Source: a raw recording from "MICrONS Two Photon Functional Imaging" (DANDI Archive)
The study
The MICrONS project imaged excitatory neurons in about a cubic millimetre of one male mouse's visual cortex (75-81 days old), where primary visual cortex meets three higher visual areas. The same tissue was later reconstructed by electron microscopy, to ask how visual responses relate to synaptic wiring.

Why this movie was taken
It is one of many scans made to collect single-cell responses across the volume; this clip was not chosen for what it shows. The mouse was awake, head-fixed on a treadmill, with screens shown to the left visual field. Single panel: two-photon GCaMP6 fluorescence (brighter as calcium rises with firing), one plane 220 µm deep, 1100 x 620 µm, 2.5 µm pixels. 188 frames cover 0-59.38 s, about 0.32 s apart, each averaging 2 raw frames, with light smoothing, fixed contrast and no motion or bleaching correction; the view may be rotated or mirrored. Screen: sports video to 13.8 s (new clip at 3.8 s), rendered 3D scene 13.9-23.8 s, film excerpt 23.9-33.9 s, sports videos 34.0-43.9 and 44.0-54.0 s, film excerpt from 54.1 s. Treadmill speed is near zero until about 21 s, then about 3-8 cm/s until about 57 s. Mean pupil radius ranges from 63 to 85 camera pixels. Area borders are not marked.

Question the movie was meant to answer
Which neurons in this plane change in brightness, when, and does this relate to the screen or to the animal's running and pupil size?

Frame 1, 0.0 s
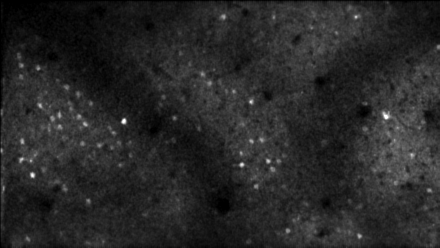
These are excitatory pyramidal neurons of visual cortex, most likely layer 2/3 at this depth, packed among the dendrites and axons that wire them together. When a neuron fires, calcium enters through voltage-gated channels and binds GCaMP6. The fluorescence rises quickly and decays over roughly a second, so it reports bursts better than single spikes. In mouse visual cortex generally, such cells respond sparsely to particular visual features, and running and arousal, which pupil size tracks, can raise or lower those responses. Changing videos and a late running bout let the scan compare both influences, though they overlap in time.

At the start the mouse is nearly still and watching a sports video, and few neurons stand out: scattered somata, densest in two clusters on either side of a broad dark band, glow above a diffuse neuropil haze. One very bright cell in the close-up seems to extend a short process, probably a proximal dendrite. A single frame cannot separate recent firing from strong indicator expression or chronically high calcium. The broad bands are probably shadows of surface vessels absorbing light, and the large dark discs probably penetrating vessels; smaller dark spots may be unlabelled or quiet cell bodies. Cells under the shadows may therefore look falsely silent.

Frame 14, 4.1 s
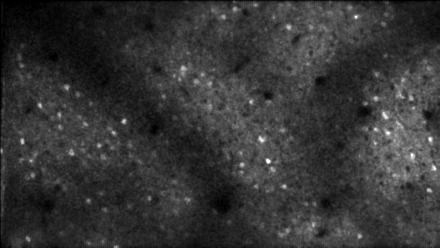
A population rise builds across the plane in two steps, strongest in the patch beyond the second vessel shadow. From 2.9 s the neuropil brightens everywhere, and by 3.2-3.5 s it is about 40% up in that patch, where several somata jump to high signal at 3.2 s. All of this precedes the clip change at 3.8 s, so the previous clip or internal activity must have started it. By 4.1 s neuropil has gained roughly another 30% and many more somata light up there together, suggesting that local dendrites and incoming axons are active too. This second step fits a response to the new clip, since visual drive and GCaMP6's rise together take a few tenths of a second, but it adds to a rise already under way. Running cannot explain it, as the mouse is still; mean pupil size changes little.

Meanwhile the brightest cell here dims over the first three seconds and then levels off, and two bright cells in the opposite cluster fade. Some of their initial brightness therefore probably reflected recent firing, not just strong expression. The vessels stay in place, arguing against lateral motion.

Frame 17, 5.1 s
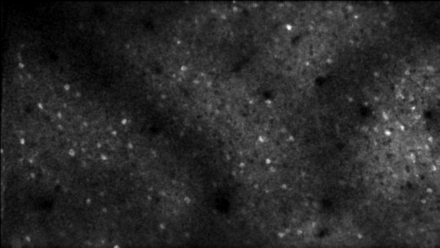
The shared activity after the clip change is subsiding while a smaller set of neurons keeps climbing. Neuropil dims across the plane from 4.4 s and further by 5.1 s, and many somata fade with it, including the brightest cell of the close-up. This fits a brief population response, with dendrites and axons firing less and GCaMP6 releasing calcium over about a second.

Against that decline, a neuron beside a penetrating vessel and one in the far upper patch go on brightening through 4.8-5.1 s. Both had switched on with the shared response at 4.1 s, so they differ from their neighbours in how long they fire rather than in when they start. A few others have later onsets: two cells near the outer vessel of the patch beyond the second shadow rise only at about 5.1 s. Sustained and late responses suggest that cells follow different parts of the video, though internal activity could do the same.

The oblique vessel looks longer from 4.8 s, so a slight focus shift may contribute to some changes.

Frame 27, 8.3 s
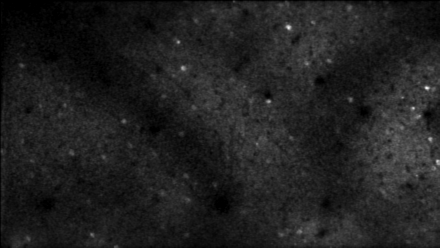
The population is moving into a quieter, sparser state while the same clip plays and the mouse stays still. After a small upturn near 5.7 s neuropil sinks everywhere, and the cluster beyond the broad first shadow loses most of its bright somata by about 6.7 s, as do two bright central neurons. Because the dimming continues for some two and a half seconds, longer than one GCaMP6 decay, firing probably tapered off rather than stopping together. Adaptation or less effective visual input could explain this; mean pupil size does not fall, so lower arousal is less likely.

The patch beyond the second shadow hands activity between neighbours. Its brightest soma at 5.1 s fades almost into the neuropil, so that brightness was mostly calcium. Meanwhile a pair near its outer edge brightens by 5.7 s; one partner then fades and the other is still bright at 8.3 s. Another edge cell stays bright too, while a third peaks around 6 s and declines. These opposite changes within one patch argue against focus drift alone.

The far-upper cell and the one beside the penetrating vessel remain bright, through sustained firing or a high baseline.

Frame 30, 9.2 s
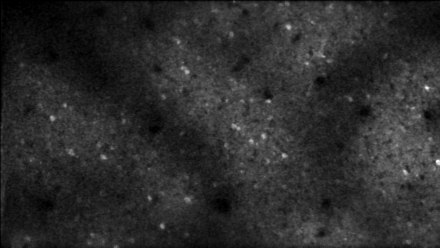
The quiet spell ends with a sudden, widespread burst of activity. Neuropil starts to brighten by 8.9 s and at 9.2 s jumps by about a quarter to a third in every region. A string of central neurons stands out in that one frame, along with several cells in the cluster beyond the broad first shadow that had been quietest. Such near-simultaneous onset in groups hundreds of micrometres apart suggests shared input, with dendrites and axons in the neuropil active too. The clip changed more than five seconds earlier, the mouse is still, and mean pupil size is falling rather than growing, so a cut or movement within the video or an eye movement is the likelier trigger; these frames cannot tell which.

Part of the change may be tissue moving axially: the fine vessel between the shadows shortens and the smaller dark profiles change more at 9.2 s than at any other moment so far. Two bright cells near the outer vessel of the patch beyond the second shadow dim in the same frame, though only modestly. The broad neuropil rise still favours real firing, but individual newcomers need confirmation in later frames.

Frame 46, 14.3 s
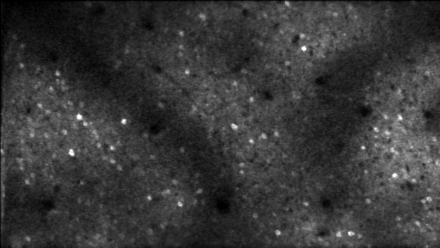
The cluster beyond the broad first shadow shifts from near silence to sustained activity, recruiting neurons one after another. A soma (or touching pair) faint at 9.2 s is intensely bright by 10.2 s and remains so through 14.3 s, which implies repeated firing rather than one decaying transient. Neighbours join between 10.8 and 12.7 s, while the cluster's brightest cell at 9.2 s fades. This staggered recruitment fits changing visual content or recurrent input, and running cannot explain it, as the mouse is still.

The patch beyond the second shadow follows a different course: its neuropil is strong at 10.2-10.8 s, weakens and stays flat until 13.7 s, then rises from 14.0 s with many somata by 14.3 s. A first-cluster cell, flat until 13.7 s, also climbs steeply over the same two frames. This timing, right at the 13.9 s switch to the 3D scene, fits an onset response. The first cluster's neuropil, however, was already rising from about 13.3 s, so the new scene added to an increase under way there. Mean pupil size is still shrinking, so a rise in arousal is not a good explanation.

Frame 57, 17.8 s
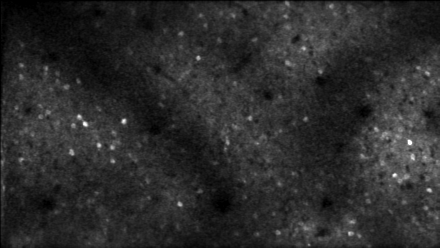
The population moves from its onset response into a sparser state, with active neurons changing while the same 3D scene plays. Neuropil dims from about 15.2 s both in the cluster beyond the broad first shadow and beyond the second shadow, somewhat faster in the first. Both rebound slightly near 16.5 s, and by 17.8 s both have lost about a third of their peak signal. Such parallel fading suggests a drive shared by the two populations.

In the first cluster, the touching pair dims gradually over three seconds, too slowly for one GCaMP6 decay, so its firing probably tapered off. A neighbour brightens by 15.2 s and stays bright. Later, the cluster's brightest cell fades as the soma beside it brightens by 17.1 s and overtakes it. A cell near the shadow's edge remains bright throughout. In the other patch, a neuron turns bright by 16.5 s while part of a nearby trio fades.

Central neurons that were active at the switch fade steadily over two to three seconds, at a pace that fits falling calcium rather than a jump in focus. Changing scene content or recurrent input could drive the handovers; running cannot.

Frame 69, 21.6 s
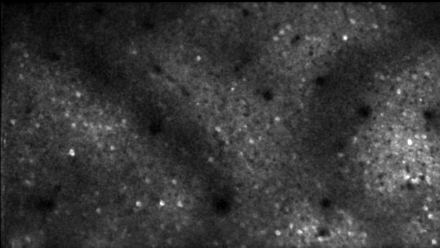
The population passes through a lull and then rises again as the mouse starts to run. After a small upturn near 18.7 s, the bottom-edge group peaks at about 19.1 s and partly fades, while the patch beyond the second shadow loses neuropil signal and most bright somata by 20.3 s. In the first cluster, several bright cells dim over seconds, but one stays bright throughout.

The recovery begins by 21.0 s, when three neurons below that cluster stand out. By 21.6 s neuropil and somata brighten strongly both beyond the second shadow and in the bottom group, each gaining more than half, with a weaker rise in the first cluster. No clip change occurred, and both running speed and pupil size begin to increase around this time, so running and the arousal that accompanies it are good candidates. In other mice, primary visual cortex depolarizes at running onset, whereas the secondary area LM hyperpolarizes [PMC5883328]. Scene content could also contribute.

Running may also have moved the tissue: between 20.6 and 21.6 s small vessel profiles change and central and upper cells are replaced, so those newly visible cells need not have just fired. The broad neuropil rise is stronger evidence of activity.

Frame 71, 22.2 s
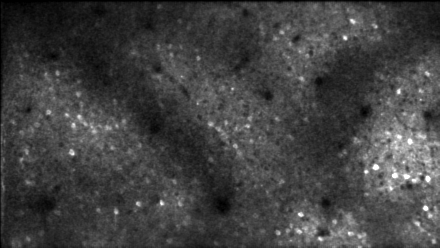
A local set of neurons in the patch beyond the second shadow now fires strongly, adding intense somatic signals to the neuropil rise that began earlier. Around the vessel there, two somata that were faint or lost in neuropil at 21.6 s, and two already visible beside it, are very bright by 21.9 s and stay so at 22.2 s. A smaller neighbour at the patch edge follows, faint and then bright. This fast, maintained rise fits bursts of spikes filling GCaMP6. Nearby cells stay dim, so any running- or arousal-related gain is probably acting on selective drive from the 3D scene or local connections rather than lifting every cell equally.

The first cluster now catches up: its neuropil gains more than a third between 21.6 and 22.2 s, the largest relative rise on the plane, and a string of its cells strengthens, though its somata are less intense. The bottom group's neuropil climbs further and one of its somata turns bright by 22.2 s. Central neurons along the first shadow are again replaced, and a fine vessel sharpens within the active patch, so some newcomers may reflect axial movement during running.

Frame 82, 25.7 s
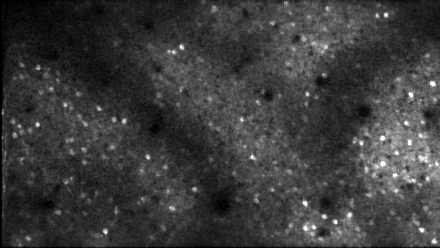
A further shared rise marks the switch to the film excerpt, then declines while active neurons are replaced and the mouse keeps running. In the first cluster, an arc of cells far from the shadow lights up by 23.2-23.5 s, before the film starts at 23.9 s, so the 3D scene, running or internal activity drove them. Within a frame or so of the switch, neuropil steps up by about a quarter in the upper patch and by 15-20% between the shadows and beyond the second one, but hardly changes in the first cluster. Several patch somata join over the same frames, two of them already starting at 23.5 s, and a first-cluster soma at the shadow's edge becomes intense at 23.8 s. This fits an onset response limited to part of the plane, though a rise already beginning cannot be excluded.

The plateau holds until about 24.4 s. The first cluster's neuropil then falls most, and cells around the patch's vessel give way to others. The bottom group recruits bright cells by 25.1-25.7 s. Running alone therefore does not sustain the shared rise.

Fine vessels change as somata turn over, so axial drift during running probably explains part of the replacement.

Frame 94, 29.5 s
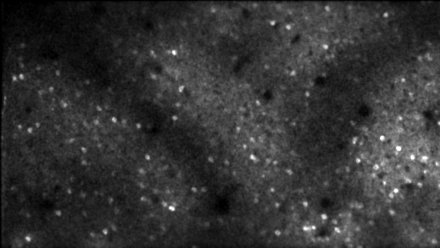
Individual neurons take turns within a population whose shared activity holds until about 27.6 s and then slowly eases, although the mouse keeps running and the film excerpt has not changed. In the patch beyond the second shadow, one strongly glowing soma dims from about 27.6 s and is nearly lost in neuropil by 29.5 s. Meanwhile a cell to its upper side becomes intense by 28.6 s, and two neighbours at the lower edge brighten in succession, the second by 29.5 s. Another soma dips slightly near 27.0 s but otherwise stays bright, suggesting sustained firing or a high baseline. Such different courses under the same running suggest selective drive from film content or local connections, with running at most setting gain.

The first cluster and bottom group lose several bright cells by about 27-28 s, while a few central neurons light up by 27.6 s.

The smaller dark profiles change gradually over these seconds, so axial drift probably contributes, particularly where two neighbouring cells trade brightness.

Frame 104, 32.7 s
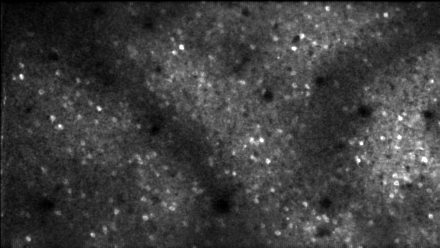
The population passes through a trough and then recovers together, with the same film excerpt playing and the mouse still running. Neuropil dims across the plane until about 30.5-30.8 s and then climbs in every region. By 31.8 s the first cluster, the region between the shadows and the patch beyond the second one have each gained about 30%, and the rise continues to 32.7 s. Neither clip onset nor running onset explains this return: mean speed has dropped by almost half and mean pupil size is unchanged. A cut within the film, an eye movement or internal activity is more likely.

Beyond the second shadow, different neurons carry the recovery. Two somata intense at 29.5-30.5 s fade over seconds, while a neighbour absent at 31.1 s is very bright by 31.8 s and stays so. A shadow-edge cell strengthens too, and another soma dims as others rise. The bottom group regains neuropil but loses its brightest cells, so the rise is not uniform gain.

By 32.7 s, several somata appear as rings, as expected when GCaMP6 is excluded from the nucleus. The focal plane probably shifted, so central and upper cells first seen then are less certain.

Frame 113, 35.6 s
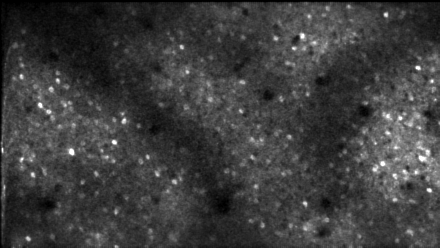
Activity shifts toward the first cluster while the shared rise seen at 32.7 s subsides elsewhere. Between the shadows, neuropil fades after about 33.7 s and the bright central pair sinks toward background. The bottom group dims too, and the patch beyond the second shadow, strongest near 33.7 s, weakens more modestly.

In the first cluster, neuropil climbs by about a quarter, from 33.7 s to a peak near 35.2 s, and neurons join in turn. Two, one first seen as a ring, are glowing by 33.7 s, before the sports clip starts at 34.0 s, so the new clip cannot have recruited them. Both then intensify and stay bright, which suggests repeated firing. Another two jump together at 34.6 s, as the neuropil there steps up, timing that fits a response to the new clip, though running continues. Elsewhere the switch brings no rise, so any onset response is confined to this cluster, which may represent a different part of the scene or belong to another area.

An earlier bright pair dims steadily from about 33.3 s over more than a second, as expected when firing stops and GCaMP6 releases calcium.

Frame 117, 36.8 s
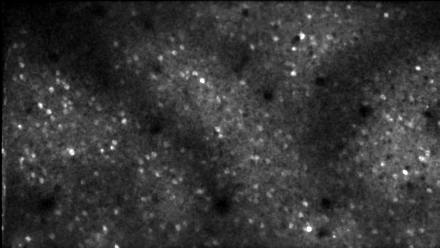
Activity shifts from the patch beyond the second shadow toward selected central neurons, about two seconds into the sports clip and with the mouse still running. In that patch, neuropil fades steadily and several somata dim with it, so dendrites, axons and cell bodies there are probably all becoming less active. One neuron goes the other way: moderately bright until 35.9 s, it becomes intense by 36.2 s and stays so.

Two distant cells, one central and one in the bottom group, jump in the same frame and also persist, which suggests a shared trigger such as a moment in the video or an eye movement reaching only selected cells. Central neuropil strengthens only slightly, to 36.2 s, and is back to its earlier level by 36.8 s, yet more somata beside the first shadow join by then. The first cluster's neuropil falls by about a quarter and its recruited neurons weaken, though many keep glowing. Running alone does not predict such opposite changes; small focus shifts leave the faint central newcomers less certain.

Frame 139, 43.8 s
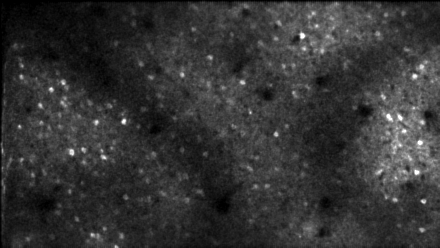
Activity swings across the plane, drains from the bottom group, then returns strongly beyond the second shadow, all while the same sports clip plays and the mouse runs. Neuropil rises everywhere to about 37.5-37.8 s and falls by 39.7 s, most of all in the first cluster, which loses over a third before recovering by 41.3 s. Its shadow-edge cell stays bright and strengthens at 39.1 and 41.0 s, while its brightest soma dims and returns at 42.9 s. Two central neurons jump together at 40.0 s and keep glowing for more than three seconds, implying repeated firing. The intense bottom cell fades from about 41 s and is near background by 43.8 s.

Beyond the second shadow, neuropil dips until 42.5 s, then climbs by nearly half by 43.8 s, with an almost equal rise in the upper patch but little elsewhere. A pair near the penetrating vessel becomes intense, while a neuron just above it fades. This return precedes the 44.0 s switch, so the next clip cannot explain it, and mean pupil size is steady. Video content or an eye movement could; such rises cannot be assigned to clip onset by timing alone. Fine processes come and go, so focus shifts may account for some individual changes.

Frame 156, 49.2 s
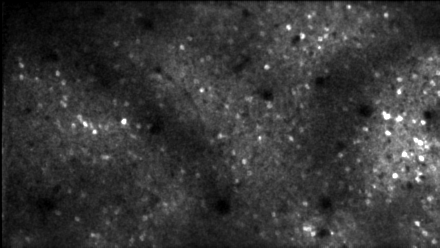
The population beyond the second shadow turns its shared rise into a longer active state, adding neurons more than swapping them while the new sports clip plays and the mouse runs. Neuropil climbs a further 10-15% just after the 44.0 s switch. Of the pair near the penetrating vessel, one stays intense while its partner sinks to less than half by 46.7 s and rebrightens by 47.3 s. A shadow-edge soma joins by 44.5 s, timing that fits the switch, but fades from 47 s. A soma deeper in the patch becomes intense by 45.7 s and a tight group by 46.4 s; these persist to 49.2 s, implying repeated firing. A pair beside another penetrating vessel at the bottom edge brightens by 45.1 s and fades after about 47 s. Because the neuropil rise preceded the switch, the clip more likely selected further cells within an already active network than started it.

The first cluster moves the other way: its neuropil and farther somata dim, while a row near the shadow strengthens from 44.8 s. Running alone does not predict this divergence. At 48.9-49.2 s neuropil ticks up everywhere as fine vessels sharpen, so the newest central and upper cells may partly reflect axial movement.

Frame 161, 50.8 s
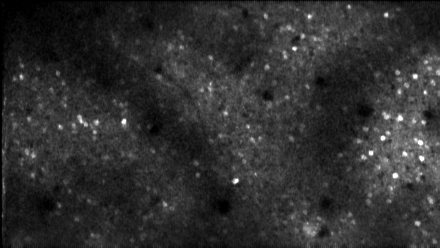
The active population beyond the second shadow recruits new neurons just before its shared drive begins to ease, with the sports clip unchanged and the mouse still running. A soma near the shadow's edge appears as a ring at 49.5 s, is intense by 49.9 s and stays so. A second brightens beside an already bright neighbour, which then dims, and an upper cell strengthens over the same frames. The rapid rise and plateau fit a burst followed by continued firing. Meanwhile one of the pair near the penetrating vessel fades gradually while its partner stays intense. Neuropil holds until about 49.9 s and then drops, most clearly by 50.5-50.8 s, in every region.

A distant neuron near the lower end of the first shadow brightens almost in step, reaching high signal by 49.5 s and climbing further. A moment in the video or an eye movement could recruit such a scattered set; steady running alone does not explain the selectivity. The pair by the bottom vessel blurs into haze, and upper cells swap within two frames, so axial movement probably contributes there and perhaps to the adjacent swap.

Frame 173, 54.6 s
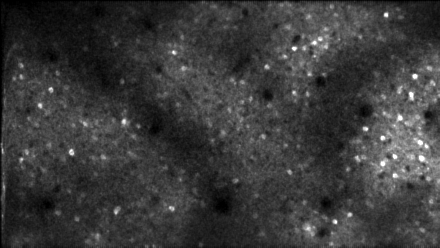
The population finishes one active spell and begins another around the switch to the film excerpt at 54.1 s. The first cluster's row near the shadow thins by 52.7-53.3 s, and the distant neuron at the lower end of the first shadow declines over some three seconds, slowly enough that its firing tapered off rather than stopped.

Recruitment resumes before the switch. An upper group strengthens by 53.3 s and stays bright, and neuropil beyond the second shadow starts to climb. At 53.7 s a close pair and another soma in that patch, with neurons near the bottom edge, jump together, so the film cannot have driven them. A first-cluster response follows: from 54.3 s its neuropil rises by about half within two frames, and three of its somata become bright, while two more intensify in the other patch. That timing fits an onset response to the film. Pupil size is already near its widest and hardly changes, so a surge of arousal is less likely. In the other patch, a shadow-edge cell bright from 52.1 s is meanwhile fading.

One first-cluster newcomer appears as a ring and small vessel profiles change, so axial movement may have exposed some of these cells.

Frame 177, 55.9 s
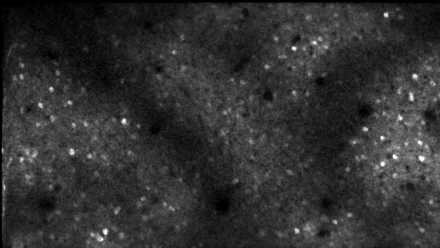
The response around the film switch spreads into new neurons just as the shared drive behind it begins to fade. Neuropil beyond the second shadow is strongest near 54.9 s and dims steadily to 55.9 s, with several of its somata weakening. The first cluster's neuropil holds until about 55.3 s before easing, so its peak comes slightly later, and it keeps recruiting: two cells in its row near the shadow appear by 54.9 s, a tight group far from the shadow fills in by 55.3 s, and another soma joins at 55.6 s.

Well below the first cluster, apart from the bottom-edge group, a neuron faint at 54.9 s is intense by 55.3 s and stays so, with its neighbour bright by 55.9 s. This suggests continued firing driven by film content or local input; steady running predicts neither the order nor the selectivity.

Several recruits appear as rings while small vessel profiles sharpen, so a focus shift probably exposed some of the fainter ones. The broad neuropil decline is safer evidence of falling activity.

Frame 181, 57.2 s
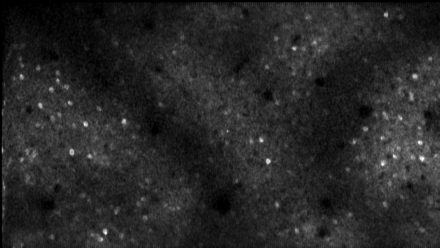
The shared activity after the film switch keeps draining away while a few selected neurons start firing. Neuropil dims across the plane, and somata weaken in the upper group, the bottom group and the patch beyond the second shadow over about a second, as expected when firing tapers and GCaMP6 releases calcium. This decline began near 55 s, during the three seconds with the fastest mean running, so the end of the bout around 57 s cannot have started it. Mean pupil size stays close to its widest, so falling arousal is not well supported either; fading visual drive or adaptation is likelier.

Against that trend, a row neuron in the first cluster jumps to high signal at 56.5 s and then dims only slightly, fitting a burst followed by some continued firing. Between the shadows, one soma is visible by 56.5 s and intense by 57.2 s, while another beside a fainter cell appears at 56.8 s and strengthens. Such selective, staggered recruitment favours film content or local input. The faint newcomers near the first shadow could partly reflect axial movement.

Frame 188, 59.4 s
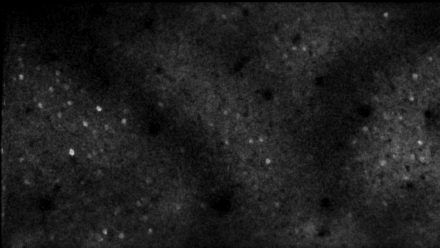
The population settles into one of its quietest, sparsest states as the running bout ends, while the film excerpt plays on. Neuropil dims across the plane to about the level of the lull near 8 s, and somata fade gradually beyond the second shadow, between the shadows and in the first cluster's tight group far from the shadow. The decline began before the mouse stopped, so fading visual drive or adaptation likely contributes. Stopping may deepen it, but mean pupil size is barely smaller than during the bout, so a large drop in arousal is not supported. Loss of the running signal itself could lower activity without it.

Two first-cluster neurons run against this trend. A ring-shaped soma that had stayed bright steps up again at 58.4 s and remains intense, implying renewed firing. A neuron near the shadow, faint until 58.7 s, strengthens at 59.1 s and is very bright at 59.4 s, as a fresh burst would produce. Neither stopping nor the distant clip switch predicts such selectivity, so film content or local input is likelier. Two faint cells below the cluster at 59.4 s are less certain and could reflect axial movement.

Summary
These are excitatory cortical neurons, most likely layer 2/3. GCaMP6 reports firing in their somata, while the surrounding neuropil reflects pooled activity of axons, dendrites and synapses [PMC5519560]. Two patterns overlapped: regional neuropil rises, and sparse somata taking turns within them.

While the mouse was still, a plane-wide rise began at 2.9 s and strengthened after the 3.8 s switch; another followed the 13.9 s switch, and a widespread burst came within a clip at 9.2 s. After a lull, activity rose from 21.0 s as running began. During the bout about 1.6 times as many bright cells were visible per frame as before it, and mean neuropil was about 1.3 times higher. It still rose at 23.8-24.4 s, sank to a trough near 30.5-31 s, and recovered. The patch beyond the second shadow returned strongly at 42.9-43.8 s, before the 44.0 s switch, and added cells through 49.2 s. The first cluster surged after the 54.1 s switch; then everything drained from about 55 s into a sparse state by 59.4 s. Lateral drift was negligible, but small dark structures changed at about 9.2, 21-22 and 49.2 s, so axial movement probably explains some turnover.

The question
Partly. The movie shows well which neurons change and when, most securely for somata that stay bright for seconds. The relation to the screen is suggestive: neuropil was on average about 14% higher in the second after the six switches than before, yet part of the rise preceded some switches (3.8, 44.0 s), and equally large rises fell within clips (9.2, 31 s). Running onset coincided with a lasting increase in active cells, but within the bout activity did not follow mean speed. Pupil size, averaged over 3 s, gave no consistent relation: it shrank from 77 to 63 pixels while activity rose at 9-15 s, grew with running onset, then stayed at 81-85 while activity swung widely and finally collapsed. Still recordings from the same animal show swings in bright-cell number of up to fourfold, so running is not needed for changes this large. No clip repeats and running overlaps particular clips, so causes remain confounded.

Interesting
1. The first cluster behaves as a partly separate population. Its neuropil correlates less with the other regions (0.61-0.66) than they do with each other (0.81-0.97), and it gained least during running. It may belong to a different visual area or represent another part of the visual field; in other mice, running onset depolarizes primary visual cortex but hyperpolarizes area LM [PMC5883328]. I am fairly confident of the divergence, less of its cause. Retinotopic maps after motion correction would test it.

2. Different switches were followed by rises in different regions: the whole plane at 13.9 s, all but the first cluster in the upper and central tissue at 23.9 s, only the first cluster at 34.0 s, and the first cluster most strongly at 54.1 s. Clip content falling on different receptive fields could do this, so the plane-wide average understates screen responses. Confidence is low with six switches; repeated clips would test it.

3. Three central neurons were bright together near 0 s, again at 33 s during running, and again at 57-59 s as running ended. They therefore do not mark a resting state; shared input, mutual connections or a returning focal plane could bring them back together. I am fairly sure the positions match, not why. Depth tracking against a structural stack, then reconstructed connectivity between the matched cells, would separate these.

